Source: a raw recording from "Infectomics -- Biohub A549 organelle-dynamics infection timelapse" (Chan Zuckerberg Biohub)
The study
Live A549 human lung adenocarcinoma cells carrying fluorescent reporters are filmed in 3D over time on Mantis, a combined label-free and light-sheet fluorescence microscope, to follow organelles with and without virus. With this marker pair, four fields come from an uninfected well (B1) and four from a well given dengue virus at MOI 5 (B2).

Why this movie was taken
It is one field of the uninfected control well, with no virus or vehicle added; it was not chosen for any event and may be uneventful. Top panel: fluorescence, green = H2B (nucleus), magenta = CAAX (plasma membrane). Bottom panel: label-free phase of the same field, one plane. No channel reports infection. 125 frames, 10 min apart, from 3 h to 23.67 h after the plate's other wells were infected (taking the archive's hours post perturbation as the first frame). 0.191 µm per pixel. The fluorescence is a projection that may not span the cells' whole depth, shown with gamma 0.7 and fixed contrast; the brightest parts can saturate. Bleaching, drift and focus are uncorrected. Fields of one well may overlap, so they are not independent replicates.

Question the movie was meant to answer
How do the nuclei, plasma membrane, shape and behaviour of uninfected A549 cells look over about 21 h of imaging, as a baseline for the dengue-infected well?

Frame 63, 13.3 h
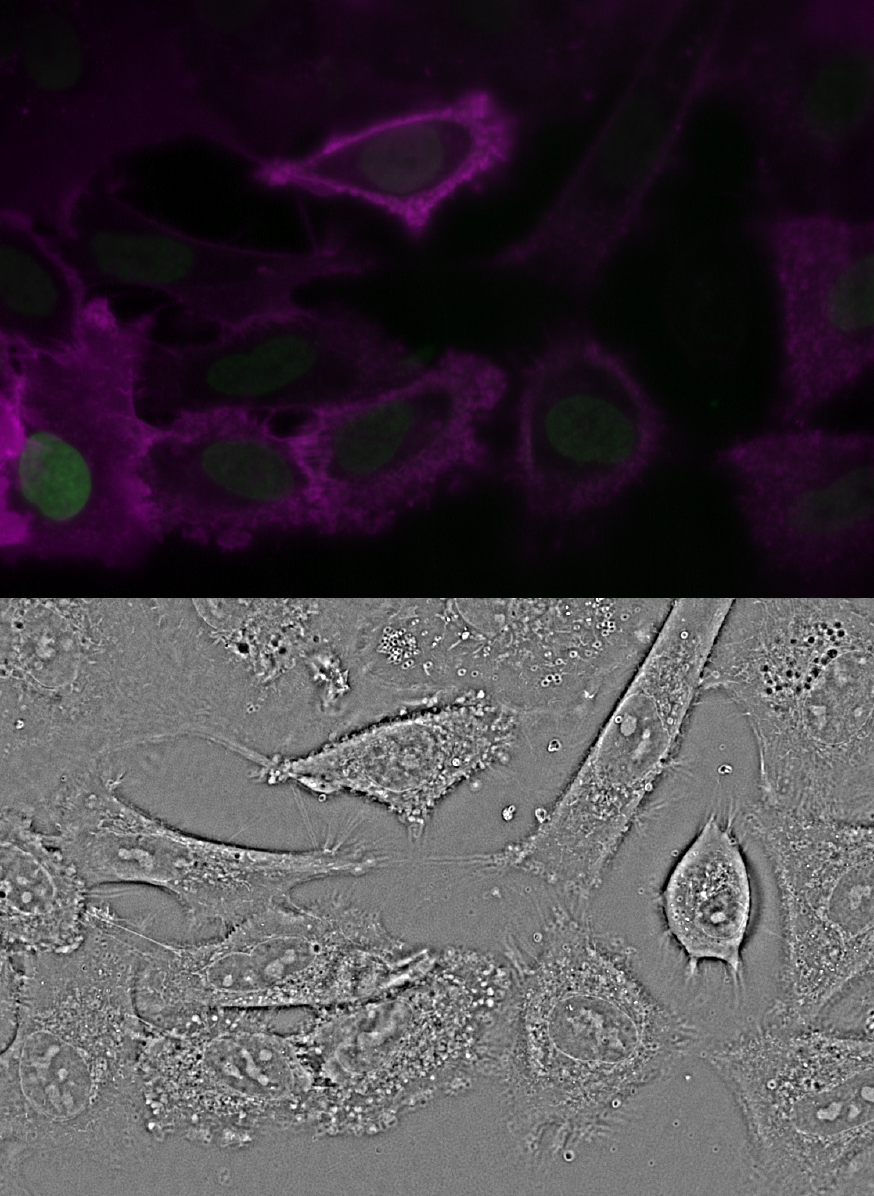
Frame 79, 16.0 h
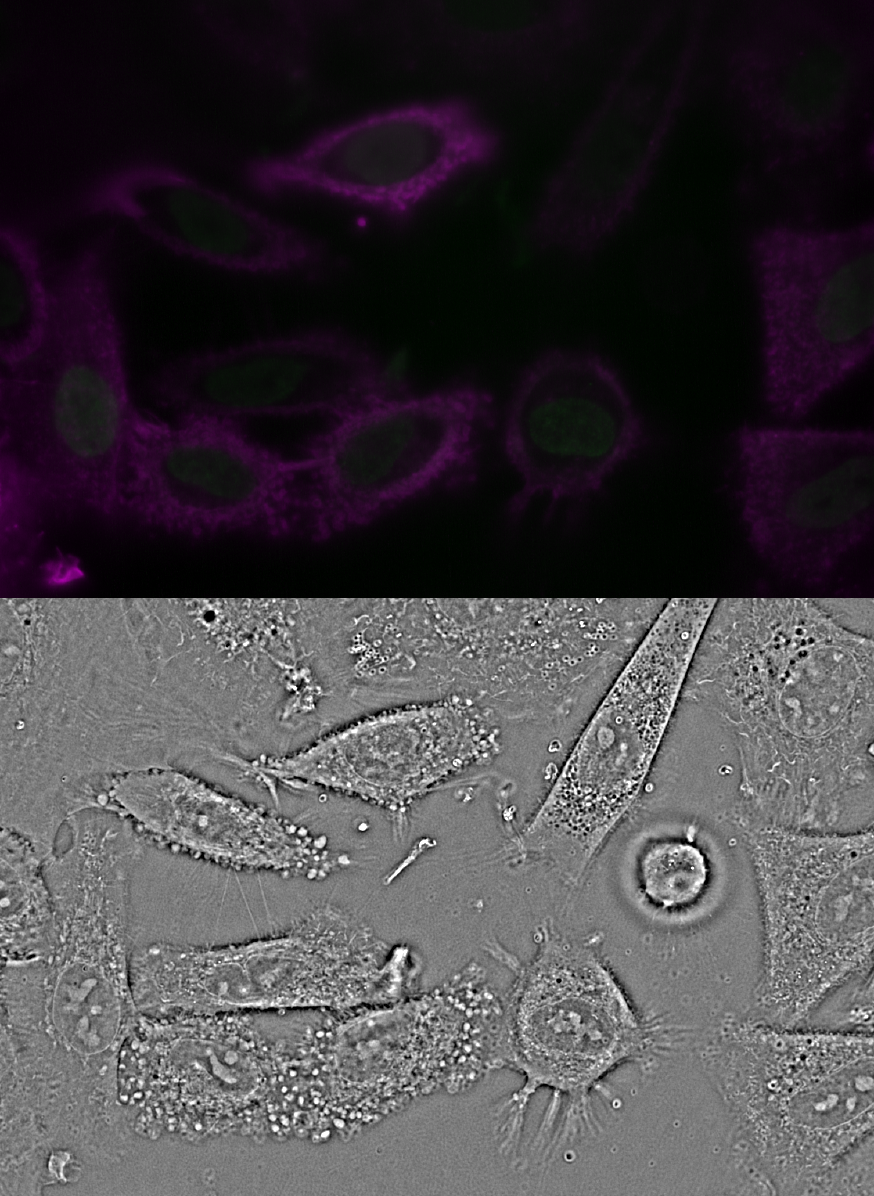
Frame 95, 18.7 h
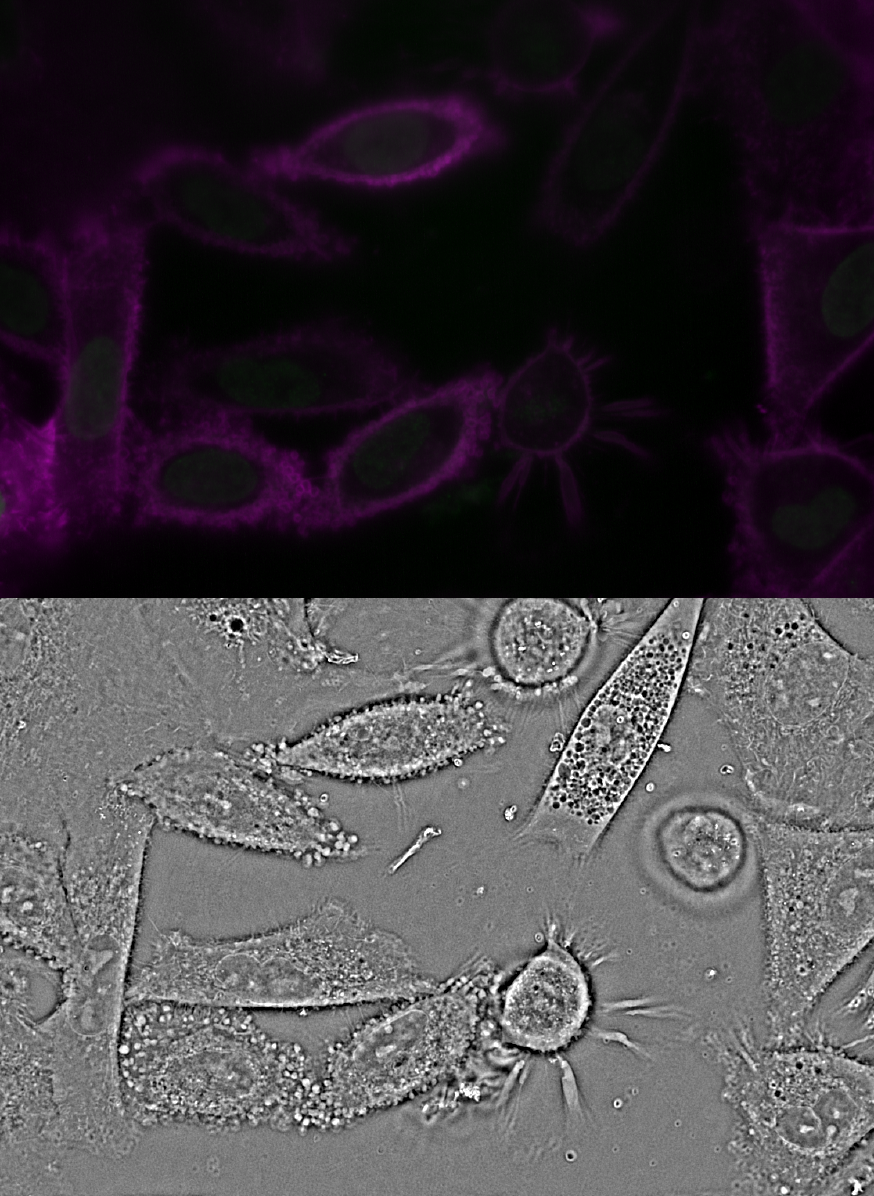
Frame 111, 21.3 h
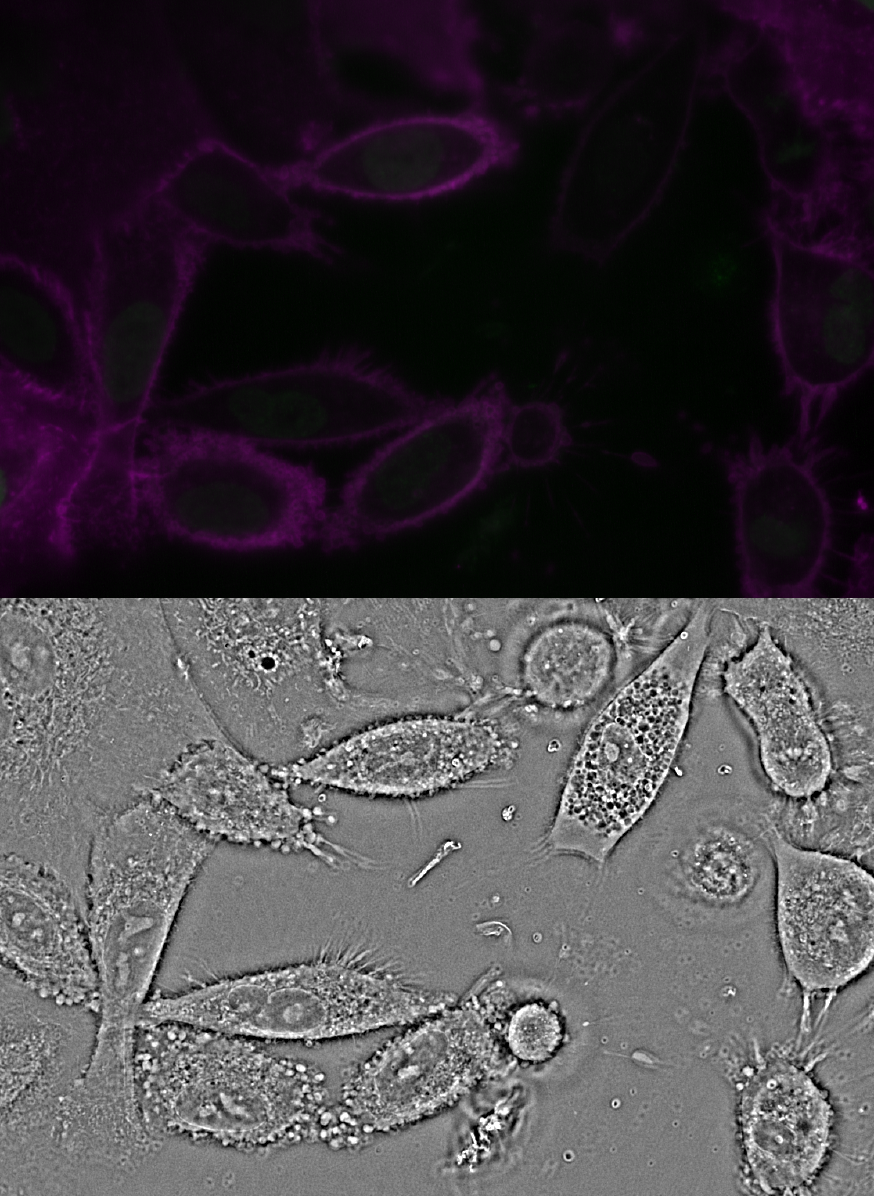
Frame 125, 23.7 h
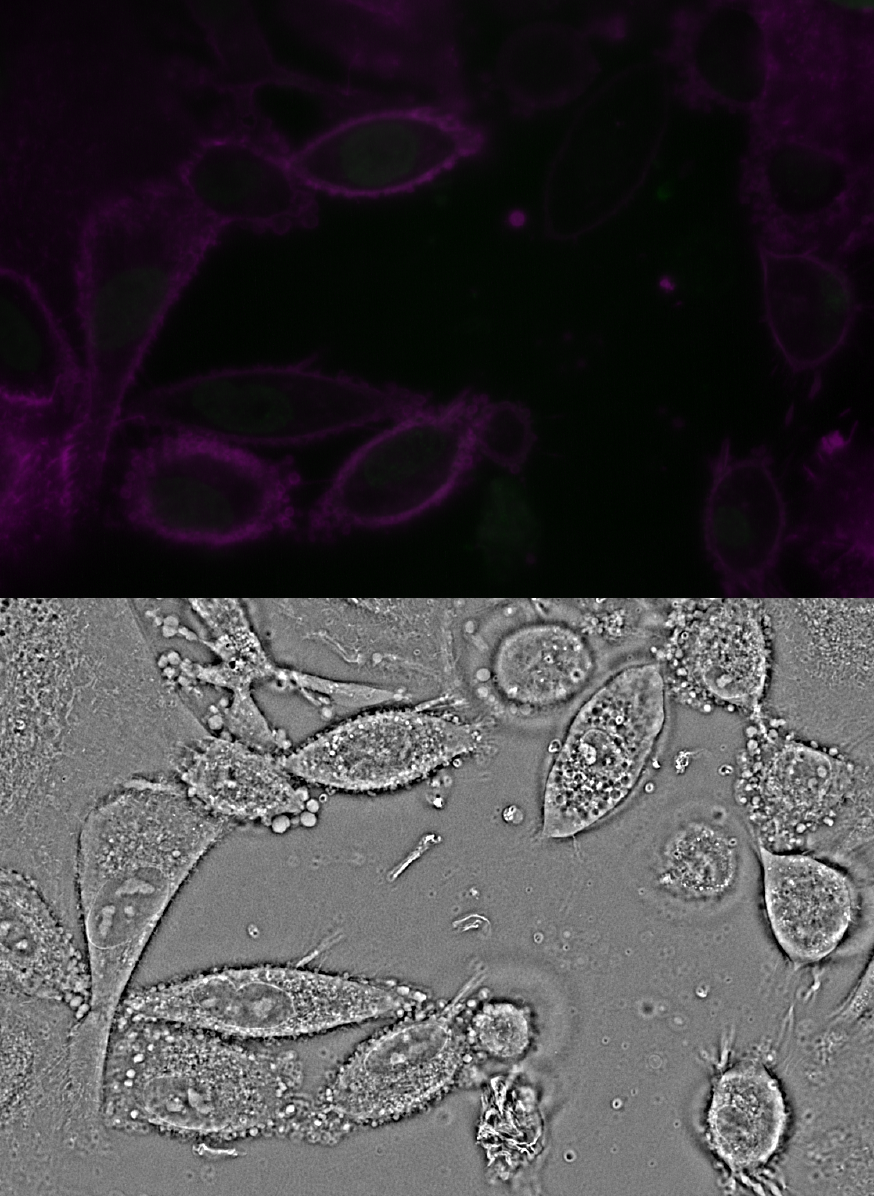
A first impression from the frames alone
A severed retraction fibre shortens into a spindle and then a stationary membrane sphere. At 20.0 h a thick CAAX-labelled fibre still points away from the shrinking cell. By 20.7 h an elongated piece lies separate, at 21.2-21.3 h it is a short spindle, and from about 21.8 h a round CAAX- and phase-visible body a few micrometres across stays at about the same place. This gives a traceable origin for one of the free membrane spheres that the notes call resealed fragments. Surface tension driving a tubule to round once its adhesion and tension are lost would explain it, and it may relate to known vesicle formation on retraction fibres. Continuity of the piece is inferred from sampled frames.

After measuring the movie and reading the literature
Dying cell's anchoring fibre becomes a ball, then empties
As a shrinking lung cancer cell lets go of the dish, a piece of one anchoring fibre pulls together into a 3.5-micrometre membrane ball that drifts and then suddenly loses its contents and label, and a very similar sequence occurs in one of five other movies.

What cannot be tested here comes first: there is no death reporter, tetraspanin marker, tension measurement or permeability dye, and no raw volume. Apoptosis, the driving force and rupture are therefore inferred.

When this control-well A549 cell rounds and shrinks, it stays pinned to the dish by about five thick membrane processes. One of the five became a sphere; the rest thinned to threads or short segments. I looked at every frame. The fibre seen at 20.0 h becomes a bulb on a thread (20.8 h), a spindle (21.3 h), an ovoid (21.7 h) and a sphere (22.0-23.0 h), going from 10.6 x 2.4 um to 3.7 x 3.7 um. Its CAAX signal shows no overall trend from 20.8 h, although it peaks at 21.3 h. Continuity, which the reader could only infer, is now seen.

Three details were wrong or missing. The piece was not free at 20.7 h: a weakening thread toward the cell lasts to about 21.8 h. It was not stationary: it moved about 7 um toward the cell and later about 7 um back while nearby debris stayed put. And it has an ending: from 23.0 to 23.3 h it loses more than 90% of its CAAX and most of its phase filling, leaving a thin ring, while neighbours are unchanged.

Rechecking changed my count of repeats. Tracing a similar empty ring backward in B2_001000, a dengue-well field, revealed a very similar sequence: a body appears where a fibre was, carries a thread, moves toward a rounding cell, rounds, comes away, and empties between two frames. That makes one of five movies opened. It is less certain, because the first step takes one frame and the ball jumps 7 um once. My tracker had missed it, so the four negative movies are weak evidence. Two events in two wells allow no statement about infection.

Could the image processing have made this? Not the rounding: single-plane phase and projected CAAX agree frame by frame. The loss of CAAX alone could come from a ball leaving a partial-depth projection, but the phase ring that stays behind, in both events, favours permeabilisation.

The rounding is published. Apoptotic cells, A549 among them, leave membrane footprints that round into vesicles about 2 um wide, described as anchored and largely intact (PMC12528690). What remains possibly new is narrow: the fibre-derived ball can come loose and then empty, 2 of 2 followed. Rupture is known for migrasomes and apoptotic bodies, so this is a modest extension, and a reminder that control-well cells also shrink and shed membrane.

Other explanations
1. Fibre reabsorbed and unrelated sphere arrives: below 2% for the main event; about 15% for the B2_001000 event, with its one-frame onset.
2. Canonical migrasome: cell shrinks in place and the body forms by shortening of a thick process, but there is no TSPAN4 marker; about 10%.
3. Pearling of the tube: thread plus bulb at frames 108-110 fits, and a small bead appears on a neighbouring thread (frames 109-111); may be one step; about 15% as main mechanism.
4. Ordinary bleb: precursor lies outside the cell edge; below 3%.
5. Ending: ball left the light-sheet projection: about 15%. For: it had just moved 7 um, and in B2_001000 the ball was blurred just before. Against: the phase plane keeps a thin ring in place in both events. Bleaching: excluded by the one-to-two-frame step.

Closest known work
PMC12528690 (opened), nearest: apoptotic adherent cells, including A549, retract and leave F-actin-rich membrane ('FOOD') that rounds into vesicles about 2 um across; the Fig. 2a caption describes light-sheet rounding at 10-min intervals (figure not seen). Same: shrinking cell, substrate-bound remnant, rounding within about an hour, cell line. Differs: death induced and verified; median about 40 vesicles per cell, reported anchored and largely intact. Left as new: a single larger ball that detaches and then empties.
PMC12401683 (opened): NINJ1 controls lysis of apoptotic bodies in macrophages; a known route to a similar ending.
PMC9950420 (opened): tension jump drives swellings on retraction fibres, stabilised by TSPAN4; living cells.
PMC9023195 (abstract only): migrasomes may rupture after release.
PMC9525614, retractosomes from broken-off retraction fibres: cited in PMC9950420, could not be opened.
PMC4490561 (abstract only): beaded protrusions shear into apoptotic bodies.

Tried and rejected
Membrane-area conservation: unusable, since fibre widths are near the optical limit. Segmented CAAX of frames 99-100 merges with the cell; ignored. Stationarity: rejected against debris. Global focus or bleaching as cause of the ending: rejected with neighbours. Automated repeat search: one false candidate (debris) and one true miss, so it cannot support absence. Ring-radius fit: failed for frames 123-125. CAAX half-maximum segmentation failed at frames 90-91 of B2_001000 because no ball remained to segment. Green in the body: 28-392 units without trend, no evidence of nuclear content.

